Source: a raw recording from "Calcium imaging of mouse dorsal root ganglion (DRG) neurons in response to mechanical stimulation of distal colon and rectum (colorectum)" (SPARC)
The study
The authors harvest mouse colorectum with its spinal nerves and T12 to S1 DRGs still attached, and image sensory neurons while stimulating the colorectum mechanically and then chemically, to characterise colorectal afferents and where they lie among the ganglia.

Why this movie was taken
It is one of many recordings collected to survey neuronal responses across ganglia; nobody chose it for what it shows. It films a live ex vivo T12 DRG from a female mouse, 29.9 weeks, saline group. VGLUT2 sensory neurons express GCaMP6f (brighter when calcium rises); widefield. The stimulus, inferred from the file name, is probably graded colorectal distension (steps from 15 to 60 mmHg); onset times are not recorded. Only a small share of a ganglion's neurons serve the colon. Top: fluorescence as deposited, reduced in size. Bottom: same field, aligned, each spot's rise over baseline relative to its surroundings (black none, white 4%), lightly smoothed; it hides field-wide changes, and movement, focus shifts or debris can light it up. Rings or crescents appearing with shifts are probably dust. 175 frames, one in 12 of 2100, so brief events can be missed. No time stamps (complete recordings in the series last about 30 to 35 s); scale not recorded.

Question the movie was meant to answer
Does calcium change in any neurons of this ganglion during the recording, and if so, where and when?

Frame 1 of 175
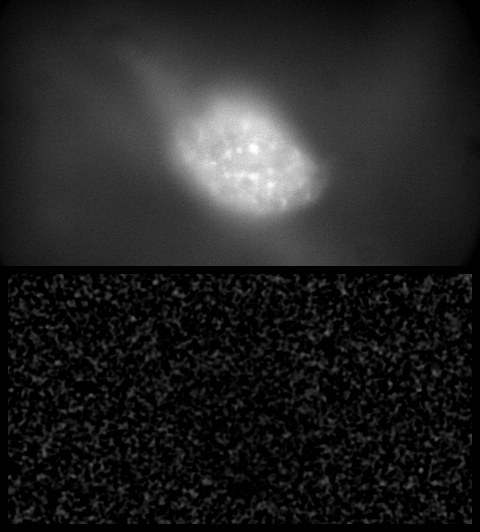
The T12 ganglion is resting: no cell body stands above the noise in the rise-over-baseline map, so no neuron shows a local calcium rise at this moment. The ganglion is the oval mass of packed sensory cell bodies, and the dimmer band tapering from one end is probably its attached nerve or root. Each neuron here is pseudounipolar, with a single axon that splits, one branch running to a peripheral target and the other to the spinal cord. In a colonic afferent, stretch of the gut wall opens mechanosensitive channels at the ending, and the spikes travel along the nerve. When they invade the soma, voltage-gated calcium channels open, calcium binds GCaMP6f and the cell brightens, typically rising quickly and decaying over about a second as calcium is pumped out.

The probable distension therefore tests which somata are wired to the colon, and most neurons here, serving skin, muscle or other viscera, should stay silent. A dozen or so somata already look bright against a diffuse glow, but brightness in one frame cannot separate high resting calcium from strong GCaMP6f expression, autofluorescence or a position near focus. The glow sums out-of-focus cells, so deeper responses could be diluted.

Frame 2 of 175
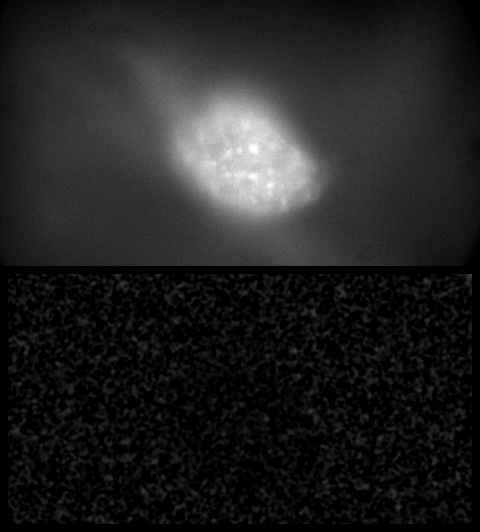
The ganglion stays at rest: no soma gains calcium between these two samples, and the rise-over-baseline map holds only fine grain, no stronger over the neurons than over the tissue-free surroundings. If this recording lasts about as long as others in the series, roughly 0.2 s has passed. A burst of spikes reaching a soma would usually lift GCaMP6f within that time and leave it raised for several hundred milliseconds, so a strong response in a focused cell should have shown. A single spike, or firing in a deep cell, could still be lost in the noise.

The same somata remain the bright ones, at about the same level, but so short an interval cannot tell steady expression from slowly changing calcium. The silence fits either a colon not yet distended or a ganglion with few colonic afferents in view; without an onset time, the two cannot be separated.

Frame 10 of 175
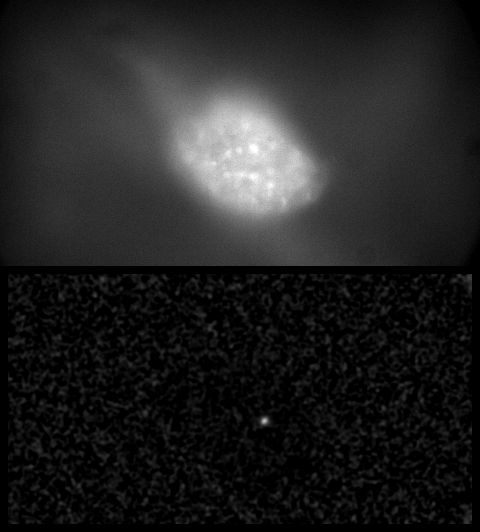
One neuron near the middle of the ganglion is now gaining calcium, the first local response in the recording. Its rise-over-baseline signal appears faintly around frame 5 and strengthens through frame 10, in the same compact, soma-sized spot just beside the brightest resting soma. The climb takes roughly a second if the recording has the usual length. That is slow for a single spike, so the soma is probably receiving a train of spikes, each adding calcium before the last is cleared.

The rise is only a few percent and hard to see in the raw fluorescence, probably because out-of-focus glow dilutes it. Movement is unlikely, since the other bright somata show no matching edges, and drifting dust should shift position. The rest of the ganglion stays at noise level, as expected if few cells share this input. The neuron may be a colonic afferent responding to distension, but spontaneous firing remains possible without an onset time.

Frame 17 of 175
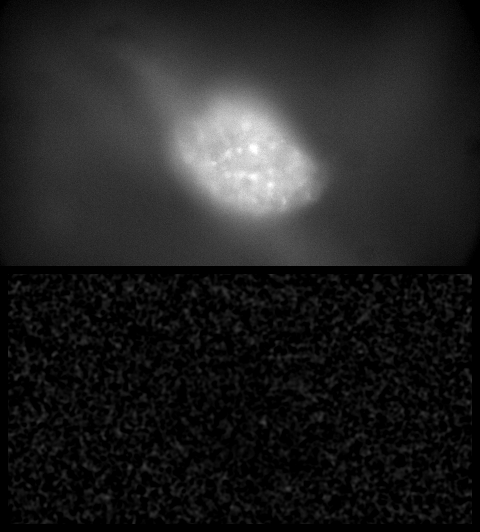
The responding neuron has stopped gaining calcium and is clearing it. Its signal holds at about its peak through frame 11, then fades step by step in the same spot, and by frame 17 about a third of the peak remains, weak but still above the noise. At the usual recording length that decline takes about a second, roughly as expected once spikes stop arriving: pumps on the plasma membrane and endoplasmic reticulum, with mitochondria, remove calcium, and GCaMP6f releases it. A smooth fall in one place strengthens the case for a real transient over drifting dust.

Rise and fall so far span about two and a half seconds, so the neuron probably fired one short burst. A slowly adapting afferent under sustained stretch would usually keep its calcium raised. The burst could therefore be a rapidly adapting response, a reply to a brief colonic movement, or spontaneous firing, and the missing stimulus timing leaves these open. No other neuron shows a lasting rise, so this cell acted alone among those resolved.

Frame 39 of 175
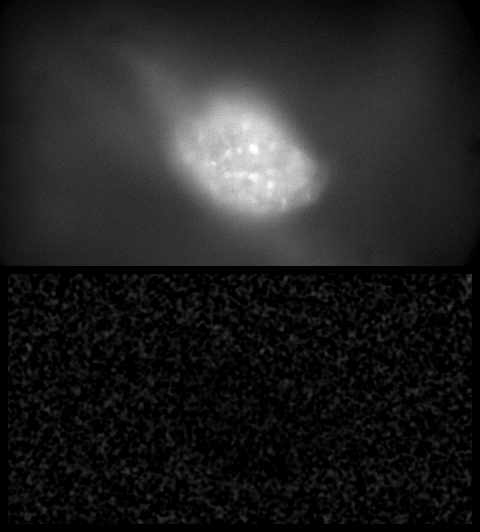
The ganglion becomes quiet again. The neuron that fired clears the last of its calcium, its faint signal sinking into the noise by about frame 23, and it does not visibly fire a second burst; no other soma gains calcium. The rise-over-baseline map then holds only grain that changes from frame to frame, and it is weaker over the ganglion than around it, so a rise as large as the earlier one should have stood out. The same somata stay bright in the raw fluorescence, so their brightness probably reflects strong GCaMP6f expression or good focus rather than ongoing bursts.

At the usual recording length the transient lasted about three and a half seconds from onset to last trace, and the silence since then about three. The cell therefore cleared its calcium fully and is not firing continuously or in rapidly repeating bursts. Sparse single spikes could still pass unseen. The quiet fits either a rapidly adapting afferent under held pressure or an isolated spontaneous burst; a second burst could help separate these only if its timing matched a pressure step.

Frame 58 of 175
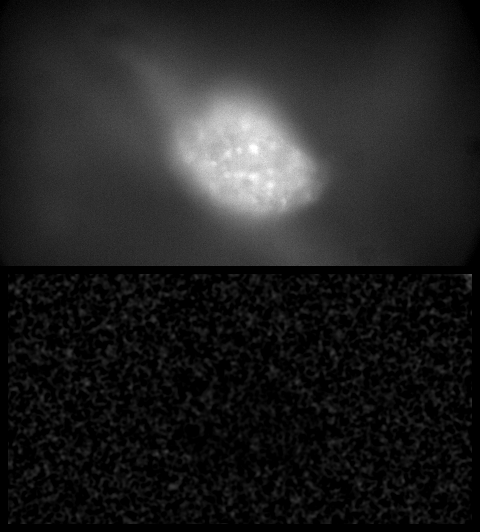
The ganglion stays silent: the neuron that fired earlier does not fire a second visible burst, and no other soma gains calcium. Across these frames the rise-over-baseline map shows only grain that reshuffles from frame to frame, with nothing persisting at the size of a cell body, while the same somata stay bright in the raw fluorescence.

At the usual recording length, the quiet since the first transient faded now lasts about seven seconds, against roughly three and a half for the event itself. Bursting every few seconds therefore looks less likely, though sparse spikes or deep cells could still escape detection. If pressure did step up during this time, it recruited no further resolved neuron. That would be plausible at T12: tracing in male mice puts most distal-colon somata in L6, far fewer in S1 and T13 to L1, and only a few scattered at T10 to T12, although T12 holds more of the proximal colon's afferents (PMC11263295). Without pressure timing, the colon may equally have been at a constant pressure.

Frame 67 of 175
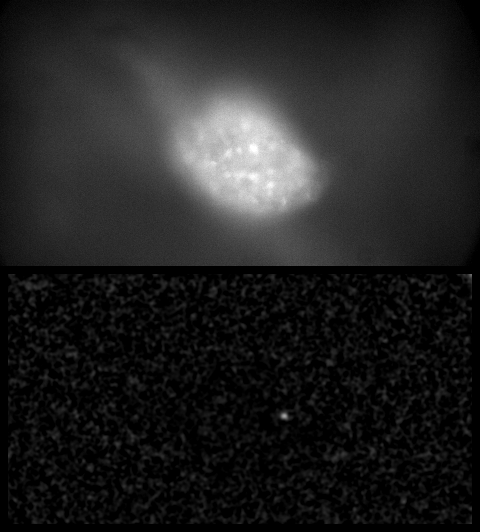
A second neuron is now gaining calcium, ending the long quiet. No soma stands out at frame 63. From frame 64 a faint, soma-sized spot appears in the rise-over-baseline map, and it strengthens through frames 65 and 67 without moving. At the usual recording length this takes about half a second, faster than the first transient, which suggests a denser spike train reaching the soma. The rise reaches about 3% and is barely visible by eye in the raw fluorescence.

This soma lies toward the ganglion's flank, about three soma widths from the brightest resting cell and clearly separate from the first responder, whose own site stays at baseline. It is therefore a different cell and not a repeat burst. The neighbours remain at noise level and show no paired edges, so movement is unlikely. A higher pressure step reaching this afferent's threshold would explain its late activation, but so would spontaneous firing. Whether the calcium stays raised or falls should show if the firing is sustained.

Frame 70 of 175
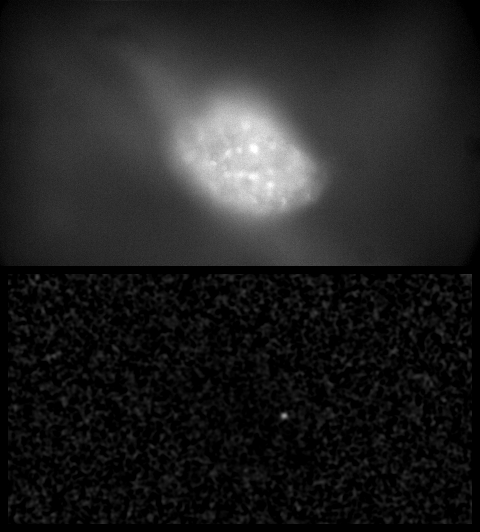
The second responder has stopped gaining calcium and is holding it near its peak. Its signal stays in the same soma-sized spot at about the same strength from frame 67 to frame 70, with any slight dimming no larger than the noise. At the usual recording length this plateau lasts about half a second. The first transient lost most of its signal in roughly twice that time, so some visible decline would be expected here if spiking had stopped at frame 67. The soma is therefore probably still receiving spikes, with calcium entry roughly balancing removal, although slower clearance in this cell could also prolong the signal.

The plateau is still too short to show a slowly adapting response to held pressure. No other soma joins in. The responder is not among the brightest resting cells in the raw fluorescence, so resting brightness does not predict which neuron fires here.

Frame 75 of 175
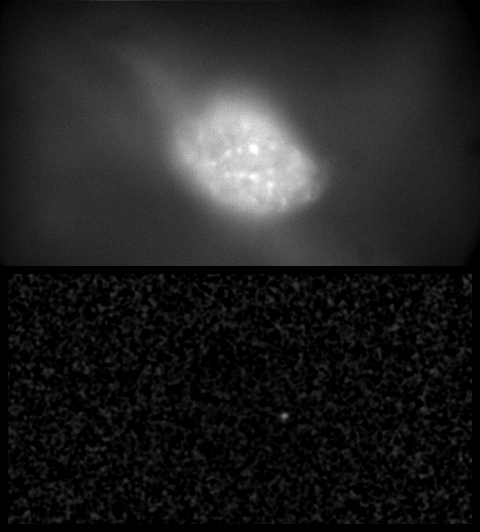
The second responder is now losing calcium, but slowly. Its signal stays fixed in the same soma-sized spot and dims gradually from about frame 71, remaining clearly above the noise at frame 75. At the usual recording length this covers roughly 0.9 s, and the signal has stayed visible for about two seconds since it appeared. The first responder lost about two thirds of its signal over a similar period after its peak, against about a quarter here, so calcium entry has probably dropped below removal without stopping: the spike train may be thinning rather than ending abruptly. A larger calcium load, or weaker pumping and buffering in this cell, would give the same slow tail without further spikes.

A gradual fall in firing would suit an afferent adapting to held stretch, but no pressure trace ties it to one. No other soma rises above the grain, so the activity remains confined to this single resolved neuron.

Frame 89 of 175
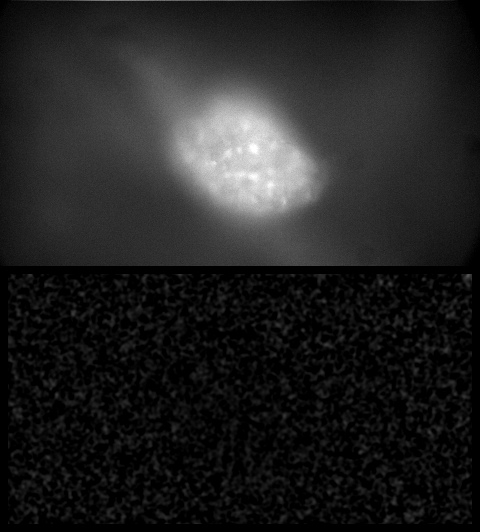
The second responder keeps its calcium raised through frame 85, then clears it quickly. After easing to about 70% of its peak, its soma-sized signal holds there, lifts slightly at frames 84 to 85, is clearly weaker at frame 87 and is lost in the noise by frame 89, a fall of under a second at the usual recording length. A cell that clears calcium this fast could not have held it up for so long on slow pumping or buffering alone, so spikes probably kept arriving, more sparsely than at first, until about frame 85 and then stopped or became rare.

The soma stays above half its peak for about four seconds, nearly three times as long as the first responder did. Its early peak, lower plateau and prompt end would fit a slowly adapting afferent during a held stretch that was then released, but a long spontaneous burst would look the same without a pressure trace. No other soma joins in, and the ganglion is quiet again.

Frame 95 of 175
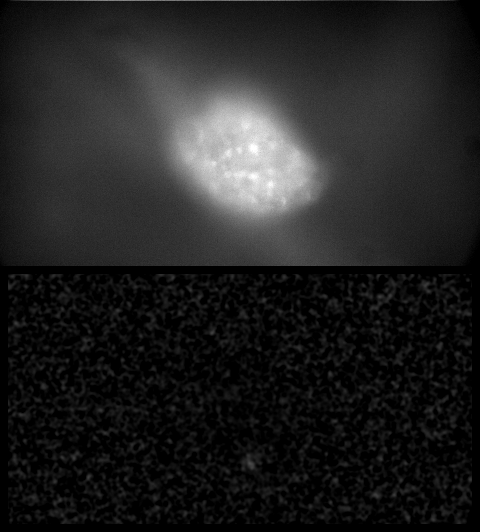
A third site is now gaining calcium, within about half a second of the quiet at frame 89. A faint patch is barely detectable in the rise-over-baseline map at frame 91, clear by frames 92 to 93, and levels off through frames 94 and 95 without moving. It lies on the opposite flank from the second responder, six or more soma widths away from it, and the second responder's own soma stays in the noise. This is therefore a newly active cell and not that neuron firing again.

The patch is nearly twice as wide as the spots made by the first two responders and rises only about 1%. The calcium is probably in a soma out of focus, whose light is spread and diluted, but a large neuron or a small group of neighbours would also fit. At the usual recording length the climb takes about half a second, so a short spike train has probably arrived. One site falling silent just before another fires could mean afferents with different thresholds or fields meeting a changing colonic stimulus, or unrelated spontaneous bursts that happened to follow each other.

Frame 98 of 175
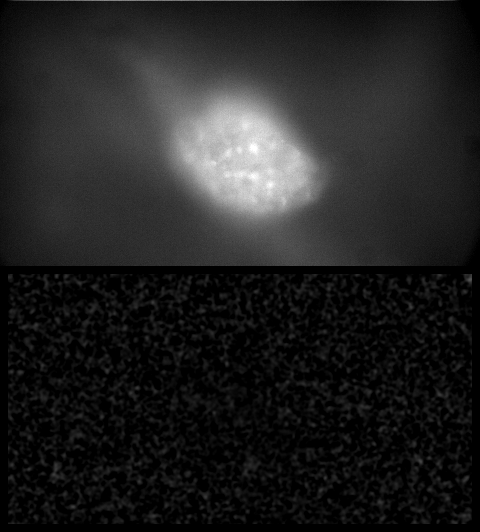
The third site stops gaining calcium and dims, without emptying. Its broad patch holds through frame 96, weakens at frame 97, and at frame 98 is reduced by roughly a third to a half, a faint patch still in the same place. At the usual recording length the dimming takes about 0.4 s. Spikes probably became sparser after frame 96, so that removal of a small calcium load and GCaMP6f's fairly fast unbinding briefly outpaced new entry.

The rise is only about 1%, so noise contributes to this dip and its exact depth is uncertain. If the cell lies out of focus, its true calcium change is probably larger than the diluted signal suggests. The neurons that fired earlier, near the middle and on the other flank, stay at baseline. Activity is thus confined to one place at a time, which gives no sign of a stimulus driving the resolved cells together.

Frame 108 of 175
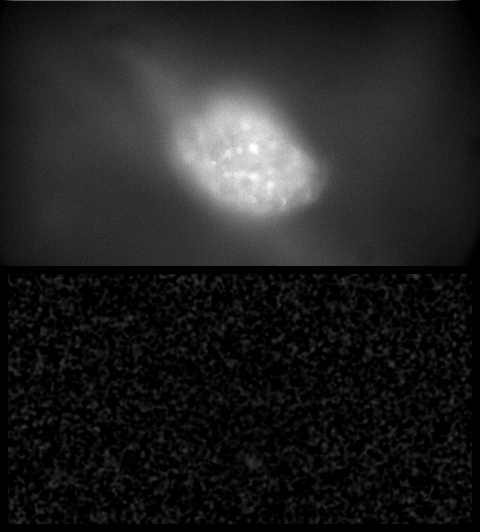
The third site recovers its calcium, so its firing dipped rather than ended at frame 98. The faint patch left there strengthens by frame 100, is clearest at about frame 103, stays visible through frame 106 and is weaker, but still above the grain, at frame 108. At the usual recording length the patch has stayed raised for about three seconds since it appeared, so further spikes probably arrived before the previous calcium was fully removed.

Because the signal returns in the patch that never quite faded, this is almost certainly the same cell or small group on the flank opposite the second responder. Fluctuating firing could reflect slow colonic contractions, an afferent near threshold under held pressure, or spontaneous bursting; if several out-of-focus neighbours share the patch, their separate bursts would also sum to an uneven signal. The rise is only about a percent, so its finer ups and downs are uncertain. Neither earlier responder joins in.

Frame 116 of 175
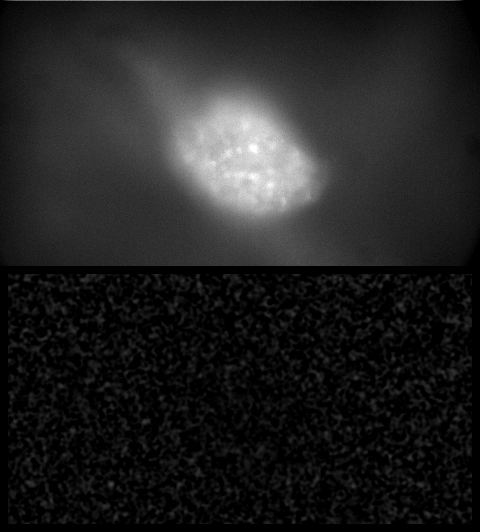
The third site keeps its calcium slightly raised for about another second, then clears it. Its faint, broad patch persists in the same place through frame 113, is barely detectable at frame 115 and is lost in the grain by frame 116. Fading here takes roughly half a second at the usual recording length, so a sparse spike train probably continued until about frame 113 and then stopped or thinned too far to resolve.

This uneven discharge, from about frame 91, therefore lasted four to five seconds, close to the second responder's discharge on the other flank. In this laboratory's earlier lumbosacral recordings each distension step lasted 5 s (PMC6513768), so two discharges of about that length, one after the other, are suggestive. But the frame interval here is only estimated, an afferent recruited at one step would usually fire again at the next, and the second responder did not. Two unrelated spontaneous bouts remain possible. No other soma gains calcium, so activity is still confined to very few resolved cells.

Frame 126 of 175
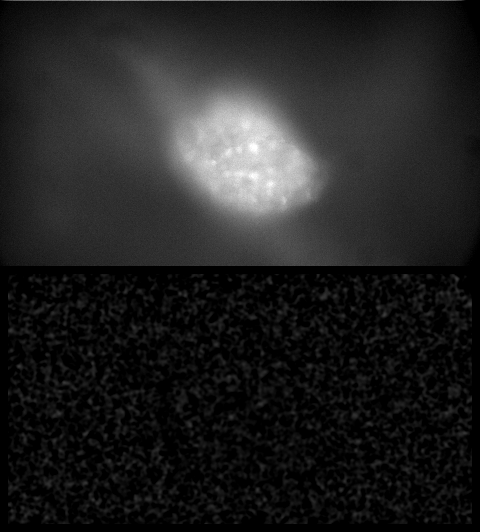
The ganglion is quiet: the third site does not reload calcium to a visible level, neither earlier responder fires again, and no other soma joins in. From frame 116 to frame 126 the rise-over-baseline map holds only grain that reshuffles between frames, no stronger over the ganglion than over the tissue-free surroundings, while the same somata stay bright in the raw fluorescence.

At the usual recording length this silence lasts nearly two seconds, much longer than the brief dip during the third site's discharge. That discharge has therefore probably ended, although sparse spikes adding well under a percent would be missed, especially from a cell out of focus. Its drive may have fallen below threshold as pressure dropped or a contraction passed, or its ending may have adapted; a spontaneous discharge could equally have run out. Two seconds is too short to exclude another episode, since the ganglion's earlier silence lasted much longer before firing resumed.

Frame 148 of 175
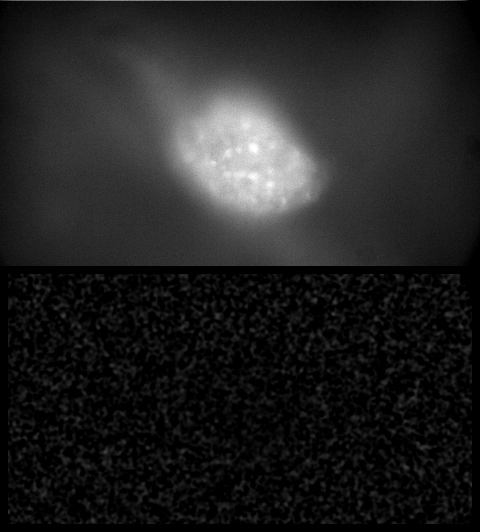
The ganglion stays silent: none of the three earlier sites reloads calcium to a visible level, and no new soma is recruited. From frame 126 to frame 148 no soma-sized patch persists in the rise-over-baseline map, and the resting somata keep their brightness in the raw fluorescence. A faint arc at the ganglion's margin near frame 130 appears as the tissue shifts very slightly, so it is movement.

At the usual recording length, about six seconds have now passed since the last discharge faded, longer than any of the three events. That makes it more likely that the firing truly ended, though weak or sparse firing would still be missed. In lumbosacral ganglia of the same kind of preparation, low-threshold muscular afferents responded at every pressure step from 15 to 60 mmHg and high-threshold ones at each step from 30 mmHg (PMC6513768). If pressure were still stepping upward here, such cells should fire again. The silence therefore fits a colon returned to low pressure, adapted endings, or cells never driven by stretch, and it gives no sign of a late, high-threshold group among the resolved cells.

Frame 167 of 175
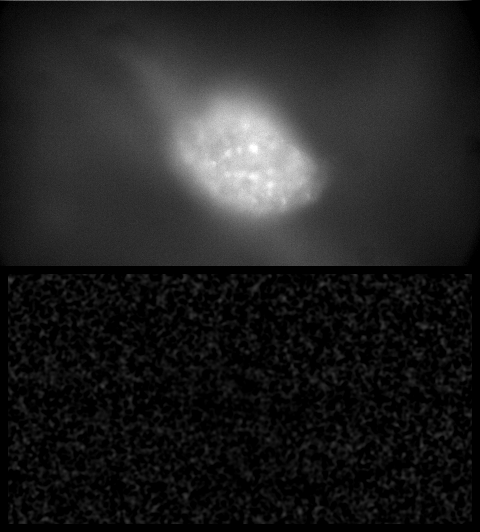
The ganglion remains silent: none of the three earlier sites reloads calcium visibly, and no other soma is recruited. From frame 148 to frame 167 the rise-over-baseline map shows no soma-sized patch that persists over the ganglion, and the bright resting somata look unchanged in the raw fluorescence.

At the usual recording length, the quiet since frame 116 now lasts about nine or ten seconds, slightly longer than the gap between the first transient and the second. Each site has therefore fired one visible episode and then stayed silent, with no sign of a rhythm at any of them. The two later episodes, on opposite flanks and half a second apart, could follow one colonic stretch or contraction that has since passed, with the endings now unstimulated or adapted, but unrelated spontaneous bouts would look the same. The silence cannot show that every neuron has stopped: single spikes, or firing in deep cells, could stay below the noise.

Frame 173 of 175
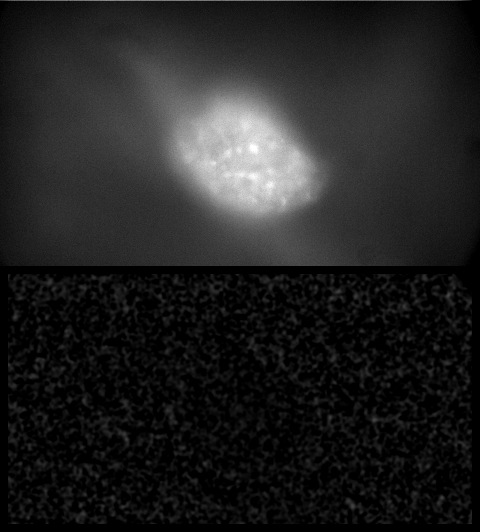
The ganglion remains quiet almost to the end of the recording: none of the three earlier sites reloads calcium visibly, and no new soma joins in. From frame 167 to frame 173, about a second at the usual recording length, no soma-sized patch in the rise-over-baseline map persists over the ganglion, and the bright resting somata look unchanged.

Calcium therefore rose visibly at three sites: a single early burst near the ganglion's middle, then a sustained discharge on one flank, then a weaker, blurred discharge on the opposite flank, followed by about ten seconds of silence. Such sparse, non-synchronous activity would fit a T12 ganglion with few colonic afferents, each with its own threshold and receptive field, but it would equally fit scattered spontaneous firing. The silent majority cannot be called non-colonic either: some may be too deep to resolve, or may have endings that this stimulus did not reach. Aligning a pressure trace, or repeating the distension to see whether the same cells fire at the same pressures, would separate these readings.

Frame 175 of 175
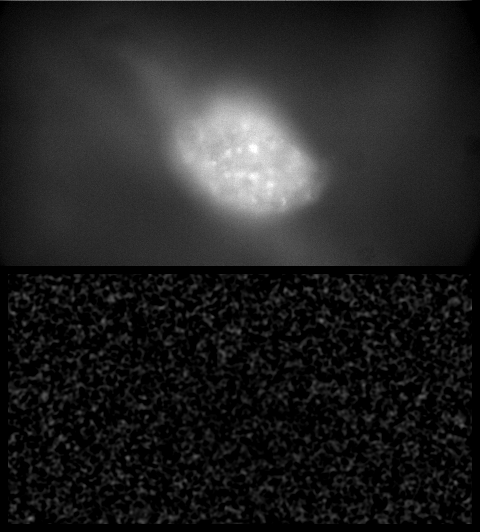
The ganglion ends the recording at rest: none of the three earlier sites reloads calcium visibly, and no other soma is recruited. The rise-over-baseline grain coarsens in the last frame, but it does so over tissue-free areas as well and forms no lasting soma-sized patch, so it is noise (probably less smoothing at the recording's end) rather than a late, ganglion-wide response. The resting somata keep their brightness in the raw fluorescence.

The calcium rises seen earlier were therefore all reversible, with all three sites returning to baseline and staying there for ten seconds or more at the usual recording length. That suggests their spike trains ended and their calcium clearance remained intact, and it argues against a lasting calcium overload in these cells. The map would hide a calcium change shared by the whole ganglion, but the ganglion's mean raw fluorescence only drifts down by about 1% over the recording, so no large shared rise occurred. Whether colonic stretch drove the firing stays unresolved.

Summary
The T12 ganglion houses sensory neurons whose spikes, when they invade the soma, open calcium channels; GCaMP6f reports the entry and brightens until pumps clear it. Nearly all resolved neurons stayed at baseline. Times below assume the usual 30 to 35 s length, about 0.19 s per frame.

One neuron near the ganglion's middle gained calcium from frames 4 to 5 (1 s), peaked at frames 10 to 11 at about 4%, and cleared it by about frame 23 (4 s), consistent with one short spike train. After about eight seconds of quiet, a second soma, toward one flank, loaded calcium from frame 64 (12 s), peaked at about 3%, held most of it until about frame 85, and cleared it by frame 89 (17 s). From frame 91 a third site, on the opposite flank, rose about 1% in a broader patch, dipped near frame 98, recovered, and was lost by frame 116 (22 s). No further rise appeared through frame 175. Each event was local and reversible.

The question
Yes: calcium rose at three separate sites, one near the middle (frames 4 to 23), one on one flank (frames 64 to 89) and one on the opposite flank (frames 91 to 116). Frames 1, 58, 126 and 175 show the ganglion quiet before, between and after these events.

The movie answers the question partly. The first two events are clear, each in a fixed soma-sized spot. The third is weaker and nearly twice as wide, so it may be one soma out of focus, a large cell, or several neighbours. Brief spikes and deep cells could be missed; the ganglion's mean fluorescence shows no large shared rise. Without onset times, the movie cannot show that colonic distension caused any rise.

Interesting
1. The middle neuron stayed above half its peak for about 1.5 s, the first flank neuron for about four. They could be rapidly and slowly adapting afferents, or simply differ in spike number or calcium clearance. Confidence is low, with one event per cell. Repeating pressure-logged steps while recording spikes from the nerve would separate these.

2. The sites fired one after another, each once, and the two flank sites were half a second apart. In lumbosacral ganglia, low-threshold muscular afferents responded at every step from 15 to 60 mmHg and high-threshold ones at each from 30 mmHg (PMC6513768), so a single discharge per cell is not the expected staircase response. In two companion recordings of this ganglion (probably other focal planes) the middle site was active again in both, and the first flank site in one, where it fired beside an active neighbour, but at different times from the start. The same cells are therefore recurrently active; whether the gut or spontaneous firing drives them is unknown. Logging pressure, then cutting the nerve, would test this. Nifedipine on the gut would stop contractions yet spare stretch-driven firing of colonic endings (PMC3791392).

3. The brightest resting somata showed no visible transients, and neither of the two sharply resolved responders was among them. Their brightness may reflect GCaMP6f expression or focus; high resting calcium is also possible. Confidence is moderate for the observation, low for the cause. Ratiometric imaging, then electrical stimulation of the nerve, would test resting calcium and responsiveness.

